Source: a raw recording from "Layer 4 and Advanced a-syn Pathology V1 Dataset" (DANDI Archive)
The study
Alpha-synuclein preformed fibrils, which seed Lewy-like aggregates, were injected into mouse primary visual cortex (V1), and neuronal calcium was imaged there in vivo: in layer 4 at 3-6 months, and in Thy1-jRGECO1a mice at an advanced stage (11-13 months).

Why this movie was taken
It is one of many runs, visual stimulation or spontaneous, collected to follow V1 activity. This is a visual stimulation run ("DG", read as drifting gratings) in a live Thy1-jRGECO1a mouse 11 months after injection; fibrils or control is not stated. Stimulus times are not stored. Two-photon imaging of jRGECO1a, a red calcium indicator in excitatory neurons, brighter when they fire; it does not label aggregates. Left: fluorescence, fixed contrast. Right: same field, rise above each pixel's 30th percentile in this clip (dF/F), black 0% to white +49%; fine speckle is noise, embossed edges are tissue motion. Raw rate 10 Hz, 4 frames averaged, so 0.4 s per frame; 150 frames, 0 to 59.6 s, from raw frames 836-1435 of 1500. Rigidly aligned and smoothed in space and time, so brief events are blurred. No scale; the view may be rotated or mirrored.

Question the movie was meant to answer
During a visual stimulation run, does calcium signal in this V1 field change, and if so where, when and how strongly?

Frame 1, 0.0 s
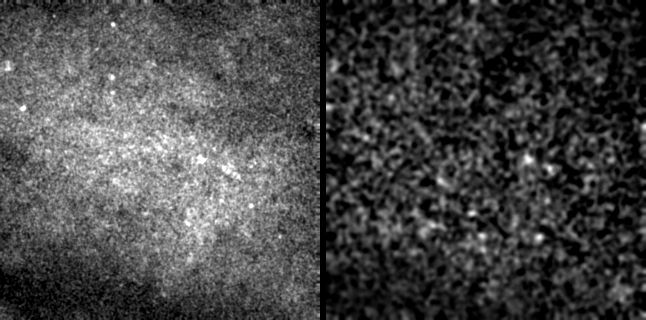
Excitatory neurons in this patch of mouse V1 carry jRGECO1a, which brightens when spikes open voltage-gated calcium channels and calcium binds the sensor. In healthy V1, drifting gratings reach cortex through the retina and thalamus, and neurons tuned to the grating's orientation or direction fire together for as long as it drifts, while local inhibition keeps the response sparse. In other Thy1-jRGECO1a mice the signal halves within about 0.1 to 0.2 s after firing (PMC6181368), so sustained firing should survive the averaging here, whereas single spikes may not. The run probes whether such responses persist 11 months after injection; aggregates are unlabelled and the treatment unstated, so pathology cannot be read from this field.

The clip opens with the neuropil, the mesh of dendrites and axons, already raised: signal averages about 8% above baseline across the field, as a diffuse lift rather than as active cell bodies. Grating-driven neuropil in other mice behaves like this (PMC5519560), but a single frame cannot show what raised it. Few somata are clearly outlined. Small bright puncta are scattered through the neuropil; jRGECO1a is known to collect in lysosomes as bright, unresponsive puncta (PMC4846379), and lipofuscin is common in aged cortex, though some puncta could be processes cut in cross-section. A few compact spots in the central and lower neuropil rise above the general lift, the strongest to more than a third above baseline, possibly calcium in dendrites or small somata.

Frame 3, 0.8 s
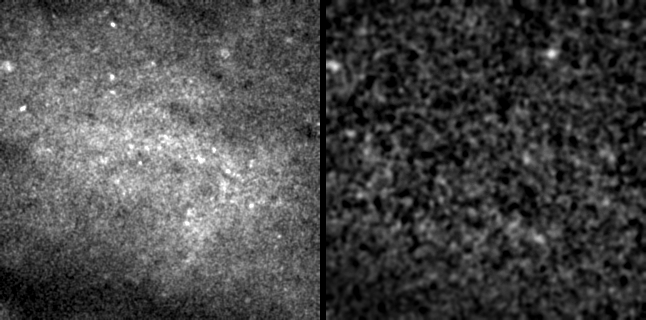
One excitatory neuron in the sparse upper part of the field raises its calcium on top of a neuropil signal that is already elevated and stays so. A small round profile, faintly ring-like, emerges at 0.4 s and is clearer by 0.8 s, its rise approaching the top of the +49% scale. The ring suggests a soma with indicator in its cytoplasm and little in its nucleus. A rise building over two frames would fit a short run of spikes more than a single one, probably with calcium entering faster than pumps clear it. A compact structure at the lateral edge also brightens, to about a third above baseline.

The cell's own rise is local: the field holds near 8% while the soma climbs from about 12% to 36%, so a shared change cannot account for it. The central and lower spots are fading by 0.8 s, as small calcium transients would. With no stimulus times, sparse visual drive and spontaneous firing cannot yet be distinguished.

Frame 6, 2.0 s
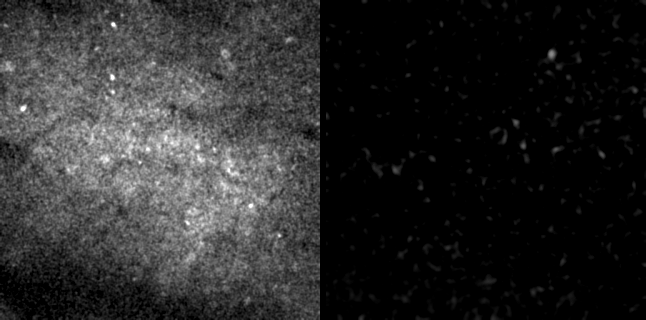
The neuropil loses calcium signal together, while the upper neuron outlasts it. The diffuse rise holds to about 1.2 s, weakens at 1.6 s and is nearly gone by 2.0 s, a fall of roughly 15% in fluorescence. Many axons and dendrites going quiet together, as at the end of a shared drive, would do this. The drop reaches the sparse, dim margins too, but the small puncta keep almost all of their brightness above their surroundings. A loss of light would dim them in proportion, and a clear change of depth would blur them, so a fall in neuropil calcium is the better reading.

The upper neuron peaks at about 1.2 s, stays high through 1.6 s, then drops but remains visible at 2.0 s, consistent with firing over roughly a second followed by calcium clearance. The structure at the lateral edge fades sooner, from 1.6 s, so the two do not follow one time course.

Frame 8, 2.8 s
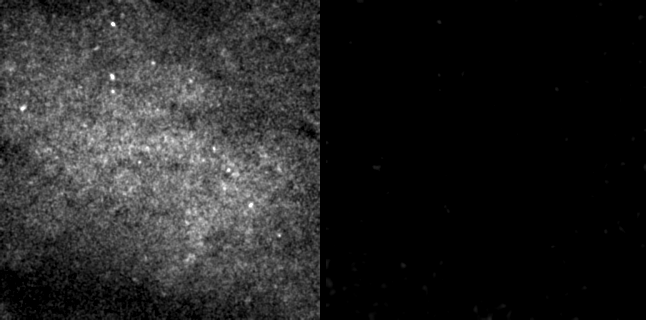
The neuropil reaches a low point, about 15% below its usual fluorescence, and the upper neuron loses its separate signal by 2.4 s. Its faint ring is barely visible by 2.8 s. Calcium clearance after firing explains this well, since the fall takes less than a second, and round profiles near both lateral edges dim with it.

The near-total black at 2.4 and 2.8 s is not ordinary rest: most of the tissue, even the dim margins, has dropped to or below its own 30th percentile at once. The puncta nevertheless hold their brightness above the surroundings and the fine texture of the tissue is unchanged, so they look sharper mainly because the neuropil around them has darkened. A shared pause in excitatory activity after a shared burst, perhaps deepened by local inhibition, is therefore more likely than a slip in depth, though a slight shift cannot be excluded. A faint round outline, possibly a soma, shows in the central neuropil without a measurable rise, again because its surroundings are dimmer.

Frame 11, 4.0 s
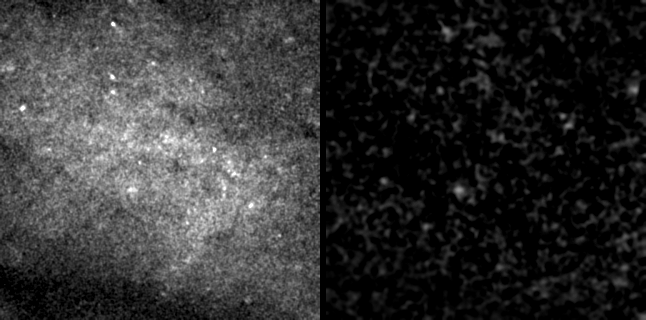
The neuropil climbs back out of its low point as calcium returns towards its usual level, without a strong response. Signal stays at the floor through 3.2 s, begins to return at 3.6 s and is scattered widely by 4.0 s, reaching the dim margins as well as the neuropil. The rise is faint and speckled, and fluorescence is still slightly below its usual level at 4.0 s, so this looks like recovery from a pause rather than a new drive. The tissue keeps nearly the same fine structure and its puncta lose only a little contrast, so a large move in depth is unlikely.

One local change stands out: a compact patch in the central neuropil brightens at 4.0 s, reaching about a quarter above baseline, along the lower edge of the faint round outline noted at 2.8 s. Calcium entering a soma or nearby dendrite could explain it, but it covers only part of the outline. Whether it persists, or spreads around a cell-shaped ring, will help decide.

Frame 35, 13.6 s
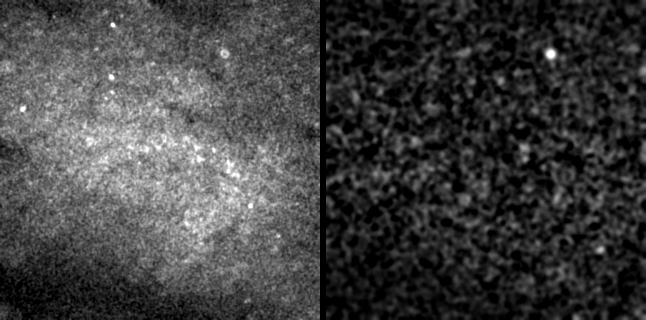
The upper neuron is active again, most likely through another short burst of spikes, and it is keeping time: its calcium has risen at about 1.2, 5.2, 9.2 and 13.6 s, roughly every 4 s. The 5.2 s pulse exceeds 40%, the 9.2 s pulse is weaker and has largely faded by 10.0 s, and the present one is the strongest so far, building from 12.8 s and exceeding +49%. Between pulses the cell returns to baseline. Its bright ring around a darker centre now supports a soma with indicator excluded from the nucleus.

The neuropil lifts with each of these pulses, by only a few percent, and leads slightly: the field is already raised at 12.8 s, before the cell stands out. A common input that weakly excites many processes and strongly drives one tuned cell would look like this, and regular repeats suit a recurring grating better than intermittent spontaneous firing.

The central patch from 4.0 s is gone by 9.6 s and formed no cell-shaped ring, so it remains unassigned. A lower compact spot rises by about 40% at 8.4 s, off this beat, then clears: probably local calcium in a dendrite or small soma. Activity stays sparse.

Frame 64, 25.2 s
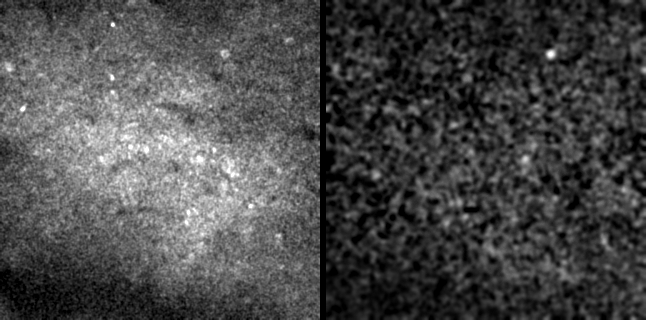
The upper neuron keeps pulsing with the neuropil, now at about 17.6, 21.6 and 25.2 s, which strengthens the case for a repeating drive. The pulses differ in size: weak at 17.6 s, then the largest yet from 20.8 to 22.0 s, when the cell exceeds +49% for more than a second while the whole field is raised by about 10%, then strong again at 25.2 s. After the largest pulse the cell falls by 22.4 s and is nearly lost at 23.2 s while the neuropil settles close to its usual level. A tuned cell would vary like this if successive gratings differed in direction, though changing arousal could also scale it.

Other structures do not share the beat. A lower compact spot nearly reaches the top of the scale at 18.0 to 18.4 s, and separate puncta peak at 23.2 to 24.0 s while the soma is dim. A round profile near one lateral edge stays raised from about 18 to 24 s, perhaps a soma firing for longer. The puncta dip slightly in sharpness near 16.4 and 20.0 s, so small movements occur, but not with each pulse. No broad, sustained recruitment of other somata is visible.

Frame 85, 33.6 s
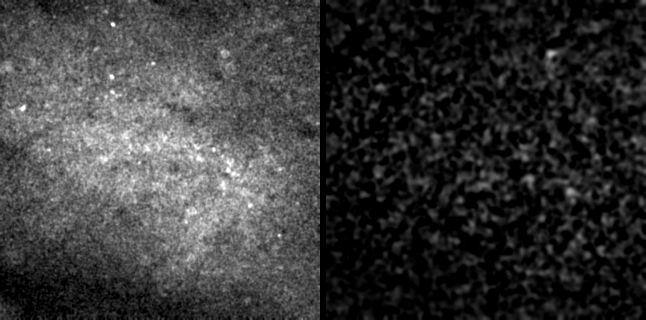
The upper neuron is only weakly active in this stretch, with pulses of about 30% at 29.2 s and again at 33.2 to 33.6 s, still 4 s apart and still riding on small rises of the neuropil. Between them the soma is lost by 30.0 s and the tissue sits low, about 5 to 7% below its usual fluorescence, from 30.4 to about 32.0 s. Such a pause straight after a shared rise repeats what followed the opening activity, and fits excitation followed by inhibition or fatigue of the input. Puncta lose about a tenth of their contrast near 28.4 s but are sharp again when the soma pulses at 29.2 s, so movement adds little to that pulse.

A second faint round profile adjoins the neuron, perhaps another soma, with little rise of its own. A compact spot elsewhere in the upper field peaks at 29.6 to 30.0 s, after the neuron and most of the field have begun to fall, then nearly vanishes by 30.4 s. A brief calcium transient in a dendrite or small soma, slightly later in the same cycle, would do this. Weak central spots at 33.6 s remain unassigned, and no broad response by many somata appears.

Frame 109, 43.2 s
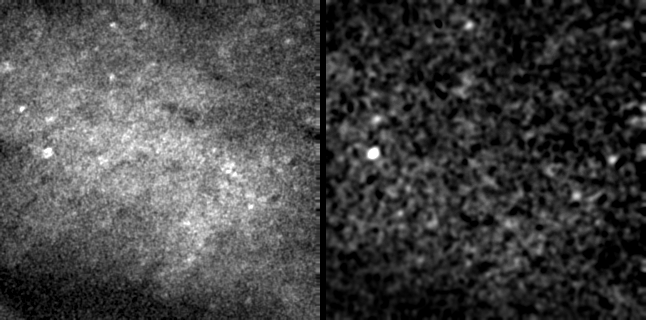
The brain moves briefly at 42.4 to 43.2 s, and a different compact body dominates as the upper neuron's pulse ends. Puncta across the field lose about a quarter of their contrast together and then begin to recover. The body, in the neuropil near one lateral edge, emerges at 42.4 s and exceeds +49% by 42.8 and 43.2 s. A burst in a small soma or thick dendrite could raise calcium this fast, but a smaller spot near it brightens too and several upper puncta dim, so a structure moving into focus is at least as likely. The field also rises again at 42.8 to 43.2 s, off the earlier beat, which movement or arousal could cause.

Before this, the upper neuron gave two strong pulses with the neuropil, at about 37.6 and 41.2 to 41.6 s, keeping its 4 s interval while the puncta stayed sharp. In the second it stays bright as the field falls, then is lost by 42.4 s, and a thin process pointing toward it, perhaps its dendrite, brightens at the same time, as calcium spreading with spikes would. A central compact spot reaches nearly +49% at 38.0 to 38.4 s with no loss of sharpness, probably a local calcium transient. Activity still involves isolated structures, not many somata.

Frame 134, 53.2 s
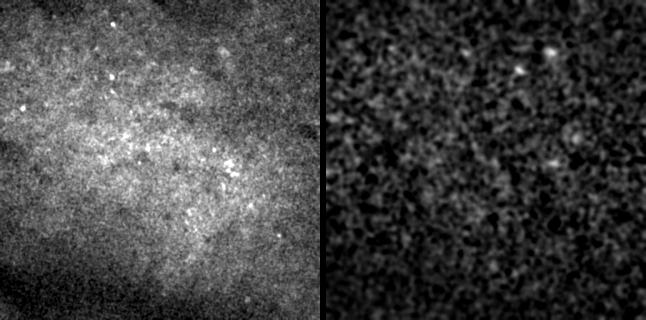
The upper neuron has kept its 4 s beat through this stretch, though unevenly: strong at 45.6 s (over 40%), barely detectable at 49.6 s, and moderate at 53.2 s, well below its 13.6 s response. The neuropil lifts each time, even at 49.2 s when the cell hardly responds, so a shared drive seems to continue while this soma's spiking varies. As before, pulses are followed by lows, the deepest at 50.4 s with recovery from 50.8 s. A second compact spot brightens near the neuron at 53.2 s, perhaps a dendrite or another small soma.

The body that dominated at 43.2 s declines over about two seconds and is gone by 46 s. Puncta are sharp again by 44.0 s, when it is still about 30% up, so the end of the movement alone does not account for its fade and a clearing calcium transient gains weight. Other compact spots flare in turn at 44.8, 45.6, 48.4 to 48.8 and 52.4 s, each above 40%. Two small structures in the neuropil brighten together at 51.2 and 51.6 s, then one fades as others appear at 52.0 s: probably brief dendritic calcium. No group of somata fires in a sustained way.

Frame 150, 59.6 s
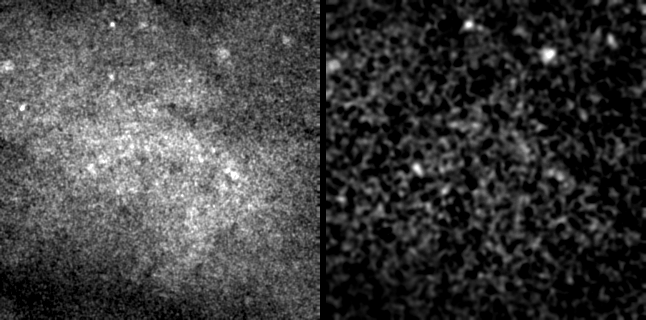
The 4 s beat breaks before the clip ends: neither the upper neuron nor the neuropil pulses near 57.2 s, and the cell rises only at 59.2 s, approaching +49% by 59.6 s. That last rise begins about 6 s after the previous pulse, off the beat. Round profiles near both lateral edges and an upper spot, which also brightened around the movement at 43.2 s, come up with it while the puncta lose about a tenth of their contrast. Spiking, perhaps with a change in arousal, and a small shift of the tissue probably both contribute here.

Before this, the neuropil dipped briefly near 54.4 s and then stayed almost flat, close to its usual level, from 56.4 to 58.0 s, with the neuron at baseline. A lapse in the stimulus, a grating this cell and its neighbours did not respond to, or a change in brain state could each explain the missing pulse. Compact spots in the central neuropil faded by 56.8 s, and a close pair in the upper neuropil persisted from 56.8 to 58.0 s, then weakened as the field rose, probably local dendritic calcium.

Across the minute, a weak shared rise in neuropil and strong pulses of one soma recur about every 4 s, while other compact structures flare alone; no sustained response by many somata appears.

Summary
Excitatory V1 neurons carry jRGECO1a, which brightens as spiking lets calcium in and dims as pumps clear it. Two things repeat about every 4 s. The neuropil rises together and then dips, about 9% from peak to trough on average. One upper soma, a ring around a darker nucleus, pulses with it, lagging by up to 0.4 s, near 1.2, 5.2, 9.2, 13.6, 17.6, 21.6, 25.2, 29.2, 33.6, 37.6, 41.4, 45.6, 49.6 and 53.4 s. Its pulses range from barely detectable at 49.6 s to beyond +49% at 21.6 s. The beat at 57.2 s is missing, and a last rise at 59.2 to 59.6 s is off-beat. Small puncta keep nearly constant contrast through the cycle, so rhythmic depth movement or light loss cannot explain most of it. The deepest dips, about 15% at 2.8 s and 5 to 7% at 30.4 to 32.0 s, are probably low neuropil calcium. The one clear disturbance of the tissue is at 42.4 to 43.2 s, when another compact body flares. Other compact spots flare singly, mostly off the beat.

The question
Yes. Calcium signal changes in a weak, field-wide neuropil rhythm and in strong pulses of one soma, most of them 30% to more than 49%. The rise scales with local fluorescence at about 7 to 8% from dim to bright tissue, unlike stray stimulus light, which would add a similar amount everywhere. The rhythm is very probably grating-driven. Another grating run from this mouse and one from a second mouse have the same 4 s period, a third mouse's run has a weaker one, and all four peak about 0.4 to 0.8 s into each 4 s step counted from the start of their recordings. Two spontaneous runs, one from this mouse, lack it. Without stored stimulus times, onset, offset and grating direction cannot be assigned. Only this soma follows strongly; a handful of compact spots follow weakly. Nothing here reads out pathology or treatment.

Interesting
1. The neuropil follows nearly every cycle while the soma's pulses vary several-fold. In other mice, neuropil responses to gratings are more reliable than those of nearby cells (PMC5519560), and tuning to a changing direction would add variation. The rhythm is certain and a visual cause likely; tuning is a guess. Sort the pulses by grating direction from the stimulus log.

2. The compact body at 42.4 to 43.2 s brightens as the tissue moves, yet is still about 30% up at 44.0 s when the puncta are sharp again, and fades by 46 s. A calcium transient linked to movement or arousal is plausible; confidence is moderate at best. Check its raw 10 Hz trace, body movement records and a depth stack.

3. Several bright puncta stay in place with nearly constant brightness. jRGECO1a accumulates in lysosomes as bright, unresponsive puncta (PMC4846379), so lysosomal indicator is a leading candidate, with lipofuscin another. That they are mostly static is fairly secure; their identity is not. Test with emission spectra and post-mortem staining for LAMP-1 and phosphorylated alpha-synuclein.

